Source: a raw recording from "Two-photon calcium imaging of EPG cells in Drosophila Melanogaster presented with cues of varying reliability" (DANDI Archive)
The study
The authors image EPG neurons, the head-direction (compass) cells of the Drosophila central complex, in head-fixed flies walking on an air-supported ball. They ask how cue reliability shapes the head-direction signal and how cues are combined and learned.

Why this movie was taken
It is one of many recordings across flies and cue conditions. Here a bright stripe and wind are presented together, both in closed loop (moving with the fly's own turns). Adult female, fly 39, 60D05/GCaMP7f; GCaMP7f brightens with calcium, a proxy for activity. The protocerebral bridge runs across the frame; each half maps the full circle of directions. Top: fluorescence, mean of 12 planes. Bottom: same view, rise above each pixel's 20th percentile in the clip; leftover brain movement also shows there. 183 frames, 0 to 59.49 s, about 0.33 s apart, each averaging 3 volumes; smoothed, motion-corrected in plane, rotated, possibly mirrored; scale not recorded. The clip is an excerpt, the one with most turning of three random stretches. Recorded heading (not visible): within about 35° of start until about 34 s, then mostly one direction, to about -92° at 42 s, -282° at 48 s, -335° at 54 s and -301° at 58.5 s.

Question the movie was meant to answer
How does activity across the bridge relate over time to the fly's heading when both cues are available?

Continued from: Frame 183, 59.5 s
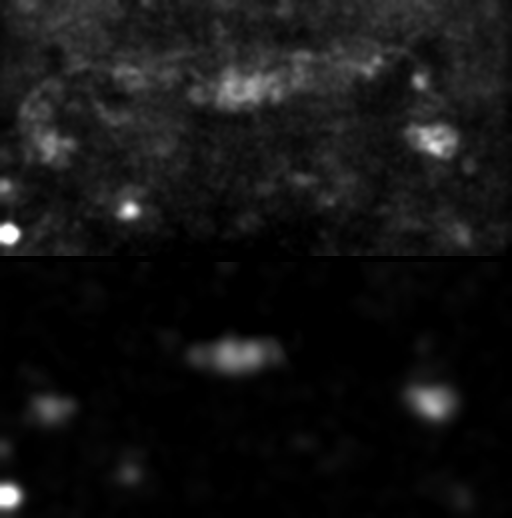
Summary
EPG neurons hold head direction as one ring attractor bump, which each half of the bridge copies. Known circuitry suggests that recurrent excitation and broad inhibition sustain the bump, turning signals shift it, and visual and wind inputs anchor it. From 0 to about 33 s GCaMP7f activity occupied one lateral arc and the glomeruli around and just beyond the midline, rocking by one to two glomeruli, with steps near 2.5, 7, 14, 16, 19 and 24 s. From 34 s both copies left this range together. They advanced in steps until about 42 s, then faster, with glomeruli ahead recruited as those behind fell silent. Between about 44.5 and 47 s they crossed the ends of their halves, more slowly, and reappeared at the opposite ends. They hovered near this seam, reached their furthest points at 54.3 and 56.2 s, then slipped back by about one glomerulus by 59.2 s and paused.

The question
The movie answers the question in part. The two copies move as one, and over the whole clip they follow heading: they go almost once around for a turn of 335°, in a consistent direction, and back up as heading returns to -301°. Many early swings also have the sign of the recorded turns, but they are often two or three times larger, and some, as near 14 s, have almost no turn behind them. Agreement breaks down in the middle. The bumps jump at 34 s while heading changes smoothly, and from about 34 to 44 s they stand 40 to 80° ahead of it (34.6 to 43.8 s). Heading catches up during the fast turn, when the bumps slow (46.1 s), and from 48 s the two agree to within about 30°. In a recording from another fly with the same paired cues, bump and heading also rotate together with an offset that wanders by tens of degrees. With one pass around the circle, a temporary slip cannot be told from an uneven mapping of heading onto the bridge. With turning, stripe and wind changing together, the anchoring contribution of each cue is unresolved.

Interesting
1. The compass ran ahead of the fly by up to about 80° and then came back into register (34.6 to 46.1 s). Weak anchoring with later cue correction, or uneven mapping, could explain it. I am confident of the mismatch, not its cause. Several passes through the same headings, and trials with one cue removed, would separate these.

2. Compact spots below the bridge brighten and fade as particular glomeruli join and leave the bump (19.3, 36.9 and 46.1 s), one of them with a delay of about a second. They are probably EPG somata, so cell bodies might report heading more slowly than axons. Confidence is moderate, since residual motion could contribute. Tracing single labelled neurons and cross-correlating soma with glomerulus would test this.

3. The two copies differ in brightness, and the imbalance changes with position: the arc-half copy is stronger at 36.9 s, the opposite lateral tip at 46.1 s. Uneven reporter expression or depth is likeliest; unequal drive is possible. I am confident of the difference, not its cause. A co-expressed calcium-insensitive fluorophore, and repeated visits to each heading, would separate these.

4. Trailing glomeruli stay active for about two seconds during the wrap, stretching the bump (43.8 to 46.1 s). The bump was slowing then, so gradual loss of drive probably adds to indicator decay. Confidence is low to moderate. Faster indicators or voltage imaging, aligned to turning velocity, would test it.

